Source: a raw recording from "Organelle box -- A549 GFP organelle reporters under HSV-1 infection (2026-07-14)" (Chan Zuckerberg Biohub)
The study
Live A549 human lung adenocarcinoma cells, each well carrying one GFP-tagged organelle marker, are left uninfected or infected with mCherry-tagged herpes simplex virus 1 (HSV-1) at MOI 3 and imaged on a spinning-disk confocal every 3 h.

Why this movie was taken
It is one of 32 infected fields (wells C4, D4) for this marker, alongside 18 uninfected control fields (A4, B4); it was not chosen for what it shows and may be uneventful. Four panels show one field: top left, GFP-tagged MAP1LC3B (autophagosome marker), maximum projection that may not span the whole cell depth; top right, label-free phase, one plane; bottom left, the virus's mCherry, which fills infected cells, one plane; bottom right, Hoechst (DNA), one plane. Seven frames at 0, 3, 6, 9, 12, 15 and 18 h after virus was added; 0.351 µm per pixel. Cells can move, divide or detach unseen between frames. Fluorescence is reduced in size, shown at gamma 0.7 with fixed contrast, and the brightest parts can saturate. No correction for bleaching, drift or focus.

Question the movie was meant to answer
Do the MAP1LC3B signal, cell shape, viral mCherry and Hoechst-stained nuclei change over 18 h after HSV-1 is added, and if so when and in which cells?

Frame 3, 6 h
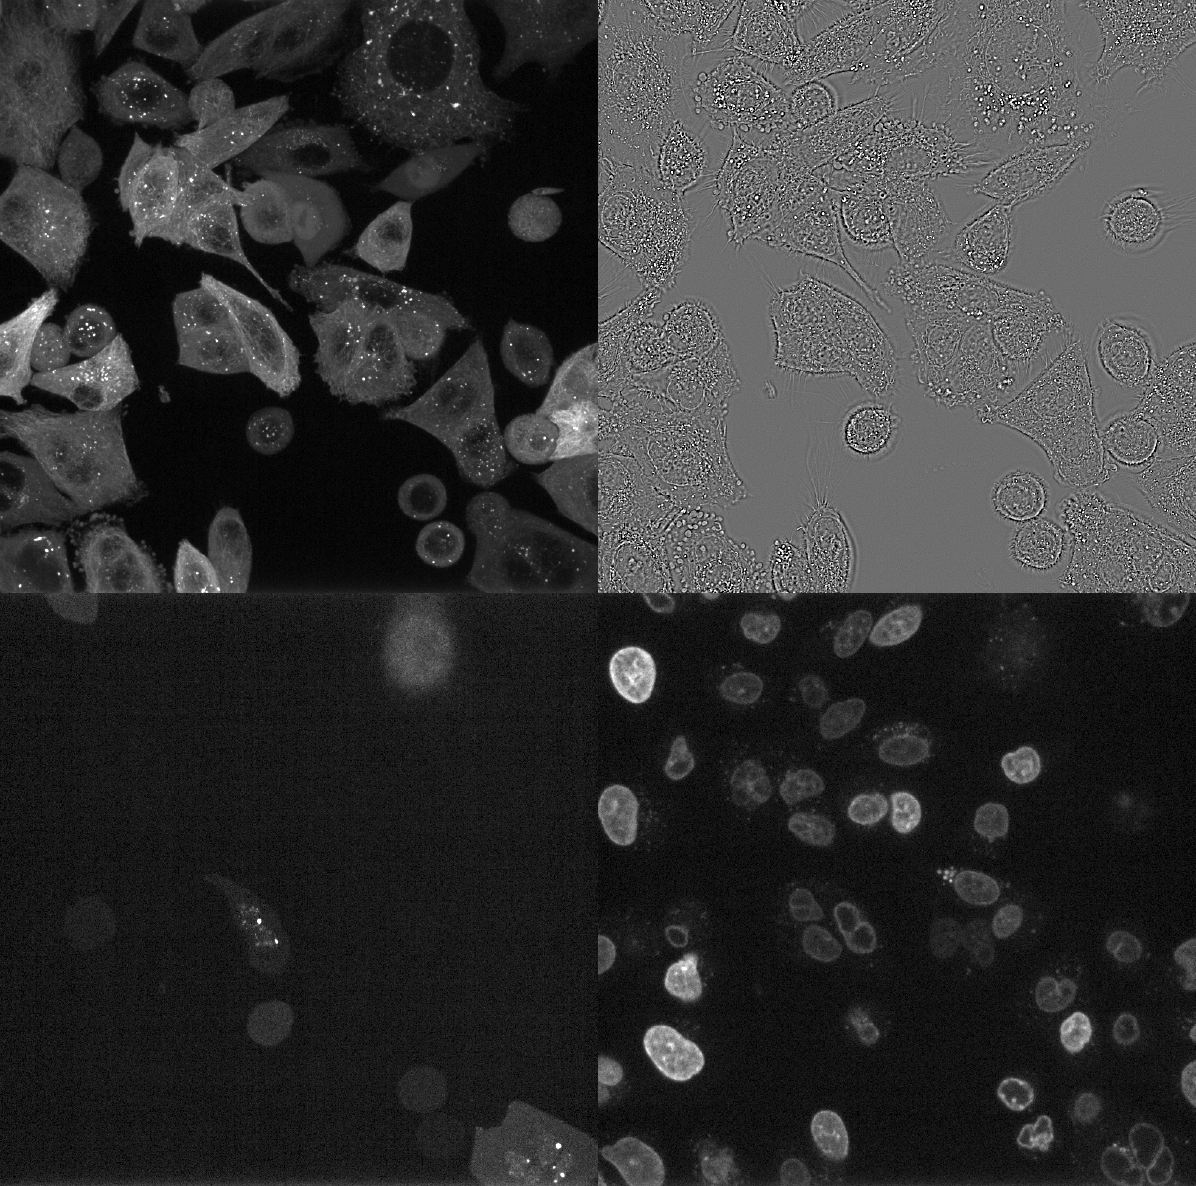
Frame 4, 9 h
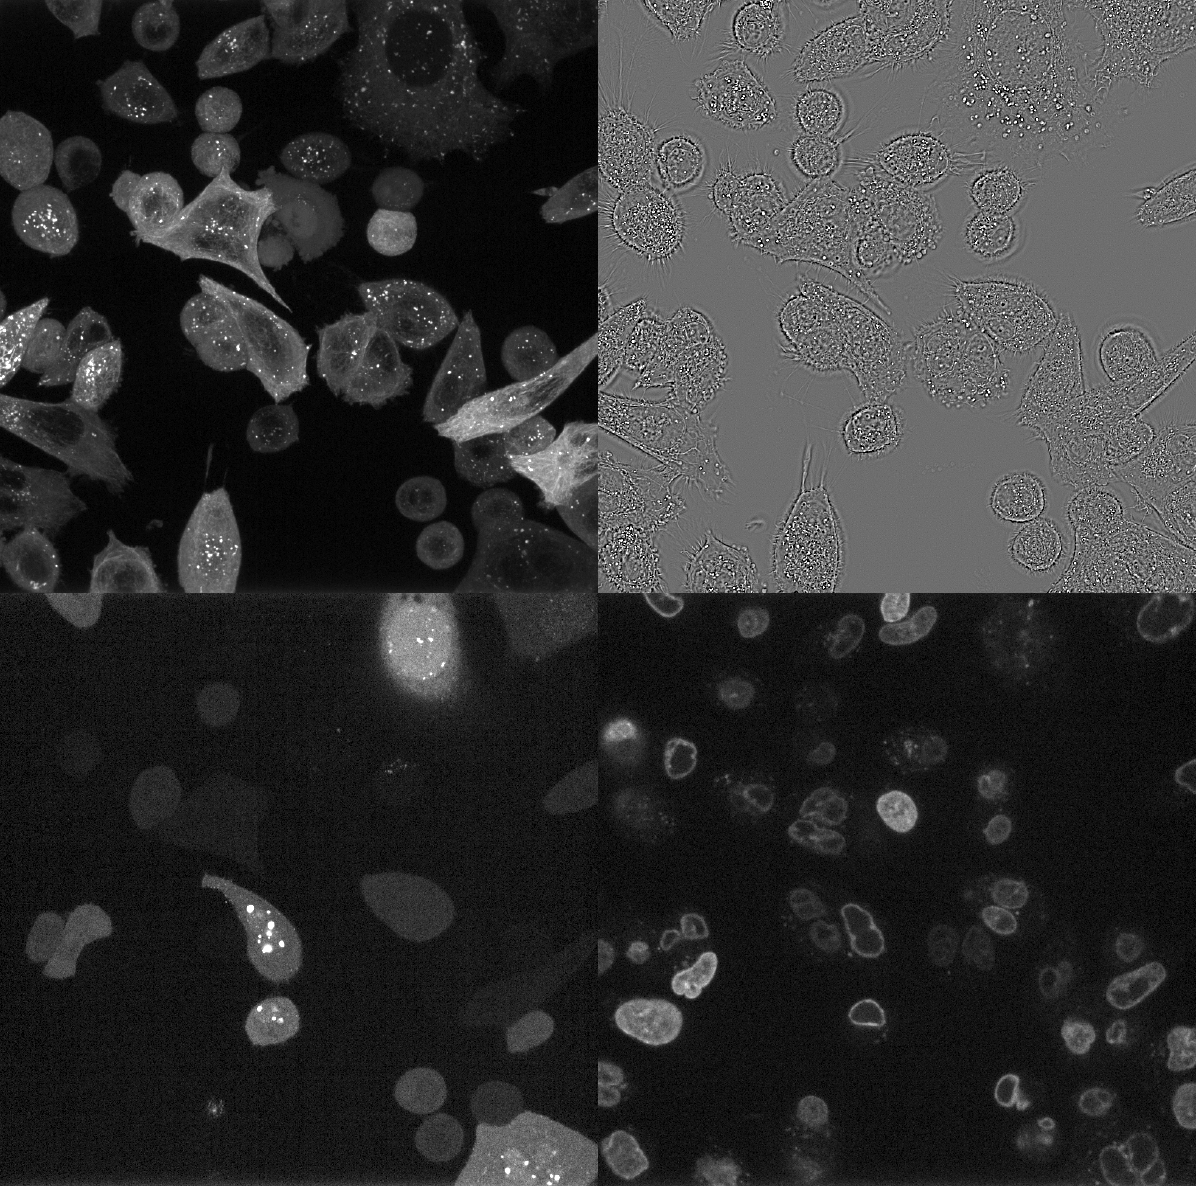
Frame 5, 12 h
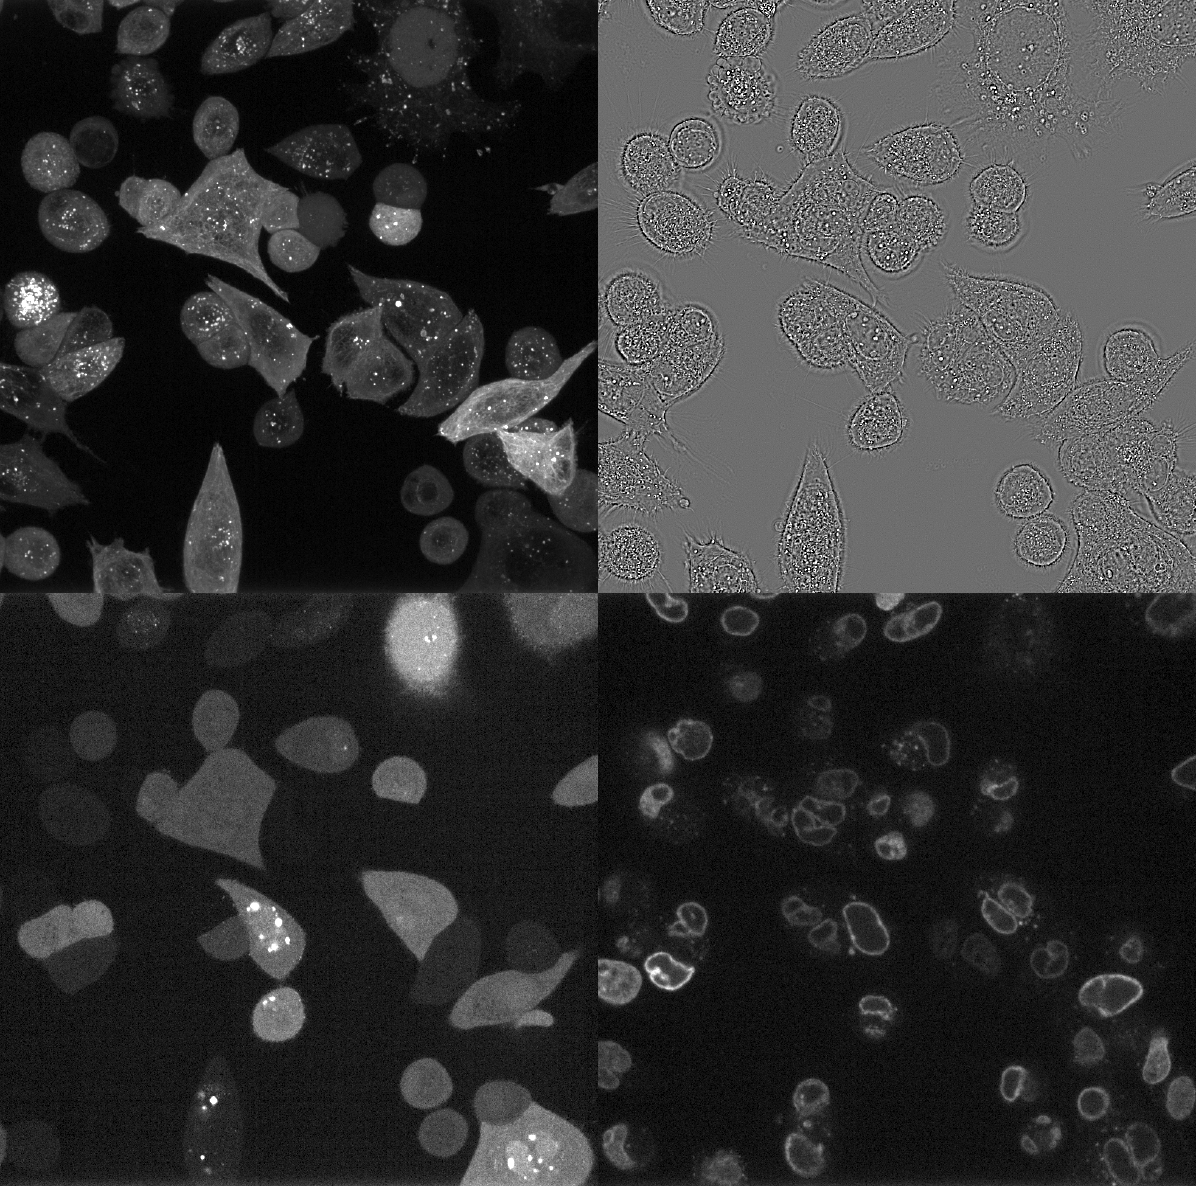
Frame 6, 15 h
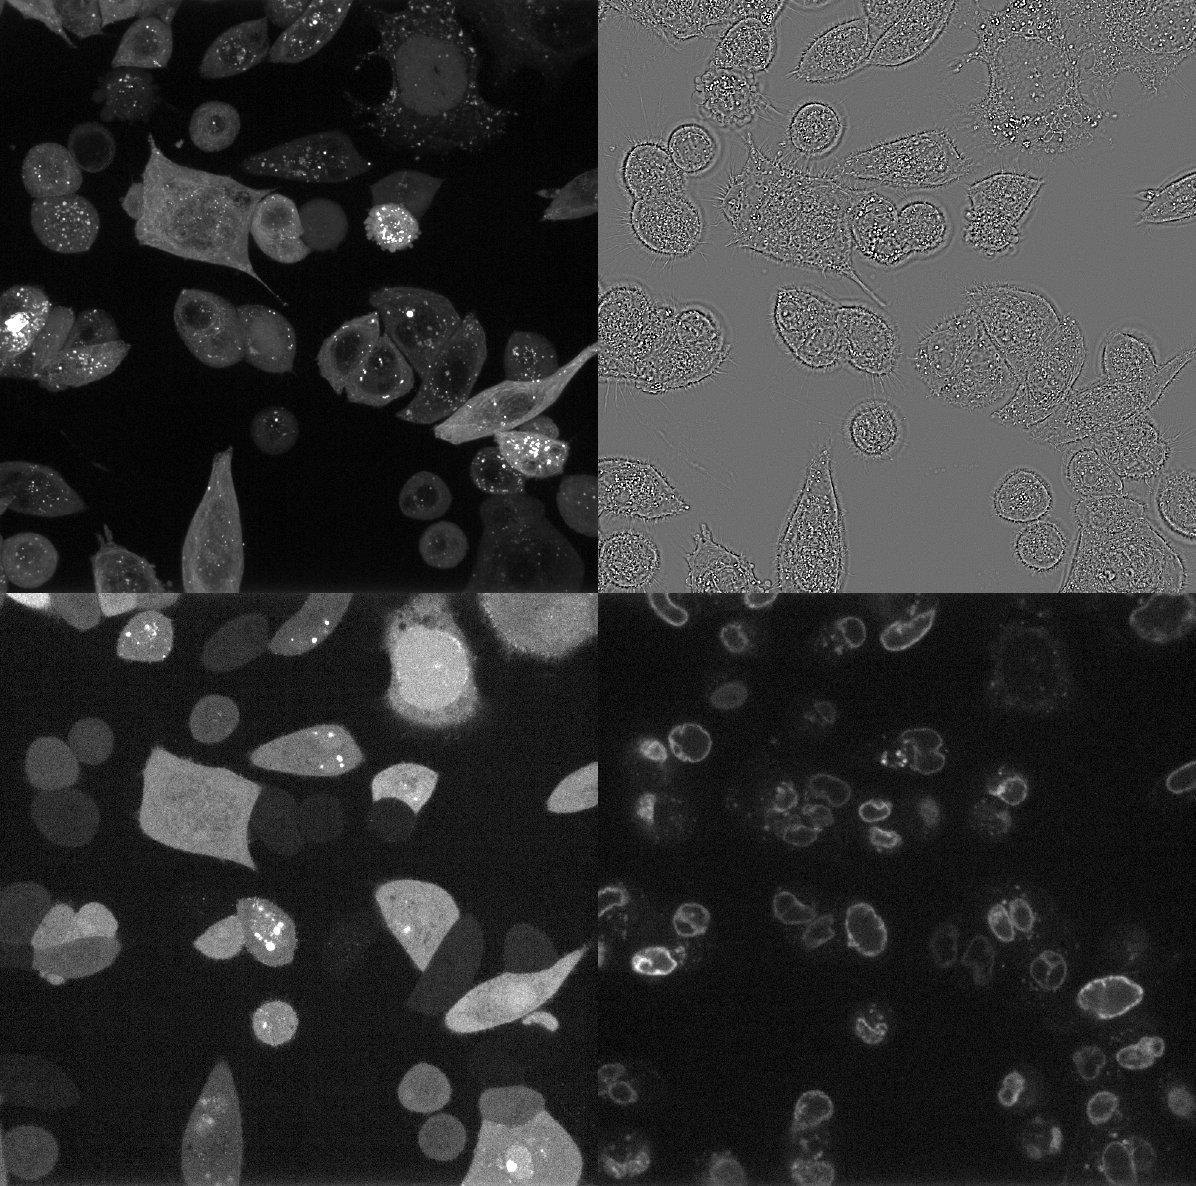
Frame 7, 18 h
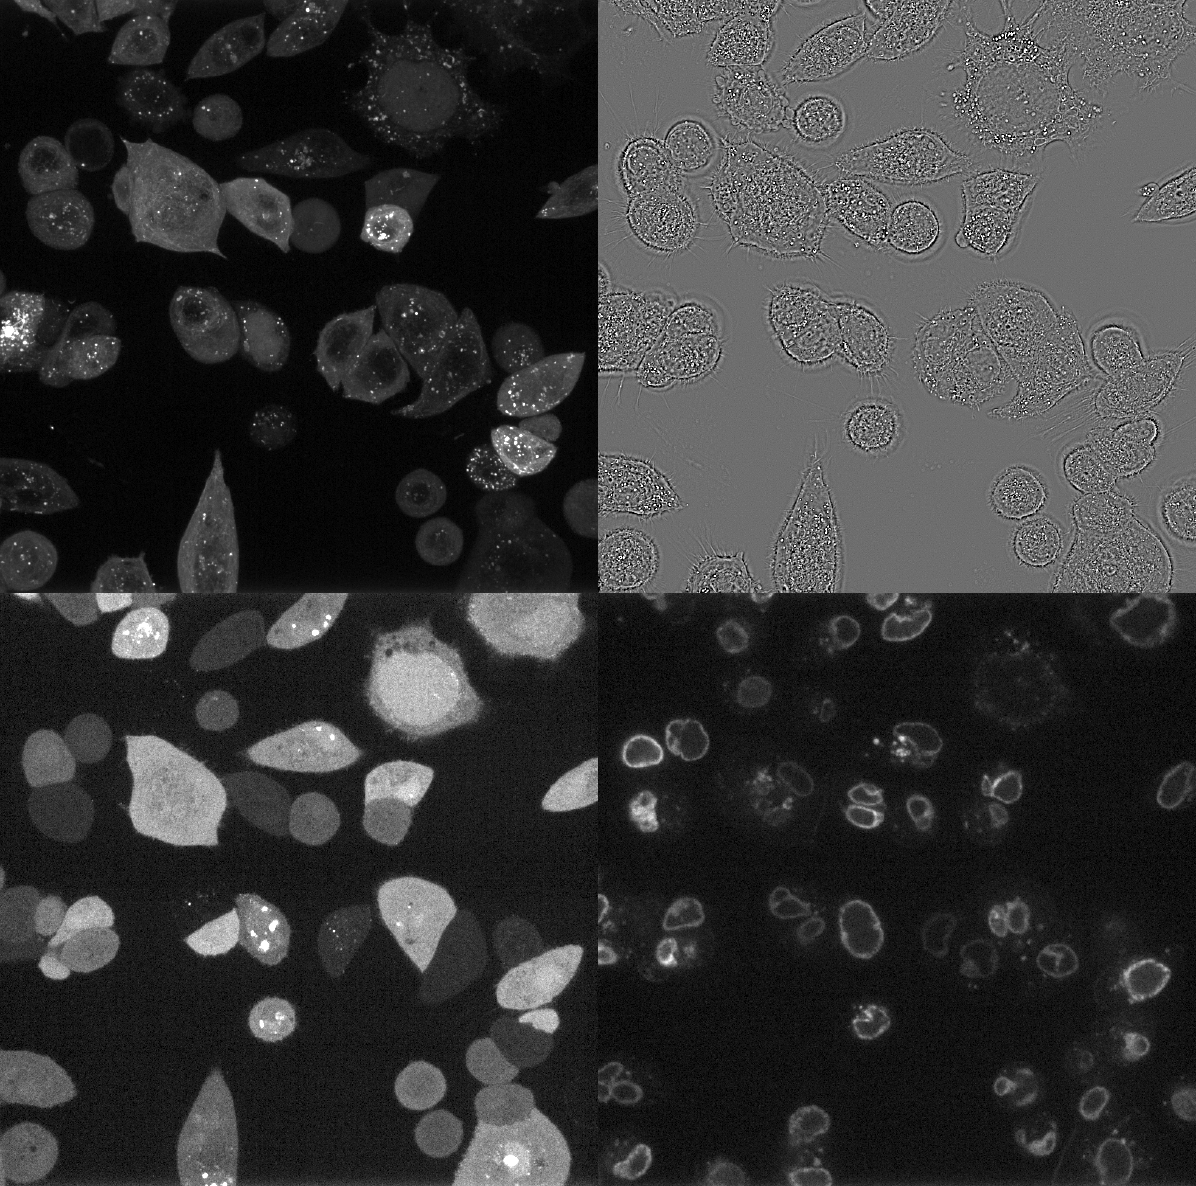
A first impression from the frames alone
The MAP1LC3B nucleus-to-cytoplasm contrast reverses in two early expressers. Seen: the nucleus of the flat cell is dark at 9 h and outshines its cytoplasm from 12 h; the teardrop cell does the same at 15 h. The notes measured a true rise in nuclear signal along with cytoplasmic loss. Established: EGFP-LC3 normally crosses the envelope slowly. Inference: infection may cause nuclear retention of soluble LC3, leakier envelopes, or release of free GFP from degraded fusion protein. The projection could also add cytoplasm over the nucleus as the cell contracts, although the flat cell reversed early in its retraction.

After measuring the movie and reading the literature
Autophagy marker floods nucleus in one infected cell
In one large, flat herpes-infected cell, the diffuse autophagy protein LC3 stayed out of the nucleus until 9 h, and by 12 h over two fifths of the cell's diffuse signal lay inside it; a second cell in the field changed similarly but was also contracting.

The tests that would establish the cause (3D stacks, envelope marker, FRAP, GFP-only line, blot) could not be run. What follows is one clean cell and three weaker ones, against 107 mCherry-positive segmented nuclei at the last frames of four infected fields.

In uninfected A549 cells of this line GFP-LC3 is mostly kept out of the nucleus: median nucleus-to-ring ratio 0.28-0.46 in two control fields. The large flat infected cell keeps this exclusion to 9 h (0.34), although viral mCherry already fills its nucleus. At 12 h the ratio is 2.87.

The flat cell's change looks intranuclear. GFP steps at the nuclear edge, a nucleolus-like hole is visible, and the cell is still spread. Nuclear mCherry rose by a quarter while nuclear GFP rose fourfold, so bleed-through fails. Diffuse nuclear signal gained 308k units and cytoplasm lost 327k. That suggests transfer rather than synthesis, but a maximum projection does not measure amounts.

The teardrop switches between 12 and 15 h (0.55 to 1.85) while contracting, so projection may contribute. Two cells in a second infected well have a bright nucleus at 15 h, yet their nuclear GFP did not rise, and one had a ratio above 1 in earlier masks. They do not replicate entry. The clean case recurs in 0 of 3 other infected movies; no convincing switch was seen in 0 of 2 controls, with one of two automated control flags not viewed.

Evidence against a general effect: late ratio does not rise with mCherry (9% above 1.3 among the strongest, 30% among the weakest), and automated reversals (19 of 539 infected steps, 2 of 317 control) are mostly in low-mCherry cells, where rounding is likely.

My preferred but untested cause is failure of the nuclear barrier. LC3 fusions cross slowly and can be nuclear-enriched (PMC2843706); HSV-1 dilates nuclear pores late (PMC6584977). Flat-cell GFP ends distributed much like mCherry, as equilibration predicts; the teardrop exceeds it. Free GFP from cleavage is not excluded. Microtubule release and mitosis fit poorly.

No paper accompanies the record. The nearest report saw no nuclear GFP-LC3 at 6 h after HSV-1 (PMC12294389), when these cells were dark too. What remains as new is the late live switch in one cell, in a limited open-access search; two relevant papers on pore gating and envelope breakdown were not opened.

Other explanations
1. Projection or rounding. A maximum projection cannot easily give a bright nucleus with a dark hole in a cell still spread, so it is rejected for the flat cell. It could have produced part of the teardrop change and most of both D4 cells: nuclear GFP 177 -> 167 with cytoplasm 126 -> 57, and 74 (9 h) -> 75 (15 h) with cytoplasm 113 -> 43. It explains most automated reversals: 19 of 539 infected steps vs 2 of 317 control; 11 of the 19 had mCherry below 50.

2. mCherry bleed-through. Rejected for the flat cell; of 121 late measurements with mCherry above 300, median ratio 0.76, 9% above 1.3.

3. Free GFP cut from the fusion. Not excluded. EGFP equilibrates within 5 min and evenly in published work, and flat-cell mCherry shows a similar ratio. Needs a blot.

4. Release from microtubules. Weak: fibrous texture had faded by 6-9 h while the nucleus stayed dark; nocodazole left the ratio unchanged or lower in other cells.

5. Mitosis between frames. Unlikely: one expanded nucleus in the same spread cell; mitosis reported almost absent by 6 h of HSV-1 infection. Three-hour gaps prevent direct exclusion.

6. Plasma-membrane leakage. Does not fit the flat cell (total signal near-constant) or the teardrop (mCherry kept).

7. Infection-independent nuclear-bright state. Exists: ratio about 1.3-1.5 in an uninfected B4 cell from 0 h and in a main-field cell at 0 h, bright from the start. So a bright nucleus alone is not a sign of infection; only the switch is at issue.

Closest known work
Nearest: PMC12294389 (passages read). Nuclear LC3B in HSV-1-infected cells judged an antibody artefact; no nuclear GFP-LC3 and no LC3B in nuclear fractions at 6 h, MOI 40, HOG cells. Same virus and reporter type; fixed, early, other cell line. Our cells were dark at 6-9 h too, so there is no direct conflict. It cites nuclear GFP-LC3 puncta in varicella-zoster infection; here the signal is diffuse.

PMC2843706 (opened): soluble EGFP-LC3 about 1.8-fold nuclear in COS-7, also enriched in HeLa, slow envelope crossing. No virus, no switch.

PMC6584977 (passages read): HSV-1 dilates nuclear pores and impairs the envelope, by electron microscopy in Vero cells; no live reporter in the passages read. It cites Hofemeister & O'Hare 2008 on pore gating and Maric 2014 on envelope breakdown. Neither was opened, and either could narrow what is new.

PMC13622259 (passages read): stretch or export block increases nuclear LC3 in trabecular meshwork cells.

PMC8673650 (passages read): capsids and marginalised chromatin.

Left as new: a live dark-to-bright switch of diffuse LC3 signal in one late HSV-1-infected cell. Nuclear LC3 and HSV-1 envelope damage are each already known.

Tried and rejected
Measurements that went against the reading:
- D4 cell at (235,256): mask ratio already 1.57 and 1.41 at 9 and 12 h although the nuclear region looks no brighter by eye (misplaced or overlapping mask), so no reversal is measured there. D4 cell at (352,267): ratio 1.00 at 6 h, 0.66 at 9 h, 1.73 at 15 h, and its mask failed at 12 h (157 px). Neither gained nuclear GFP.
- No positive relation to mCherry: late ratio above 1.3 in 30% of measurements with mCherry below 20 but 9% above 300. The idea that early or strong expression predicts the switch is unsupported.
- Infected medians rise from 0.28-0.49 at 0 h to 0.65-1.0 later, controls 0.28-0.46 throughout; the rise starts at 3 h before mCherry, so rounding is the likelier cause. In field_D_4_1 the median falls again, 0.97 to 0.67.
- Automated step detection flagged steps mostly before or at low mCherry, flagged 2 control steps, and missed the flat cell's 9-12 h switch because its Hoechst is faint. Not every flagged cell was viewed.
Visual check of nuclei above 1.05 with mCherry left four candidates: one clean, three confounded. Mass-balance masks at 0-6 h are cut by the crop; only 9 vs 12 h is used.

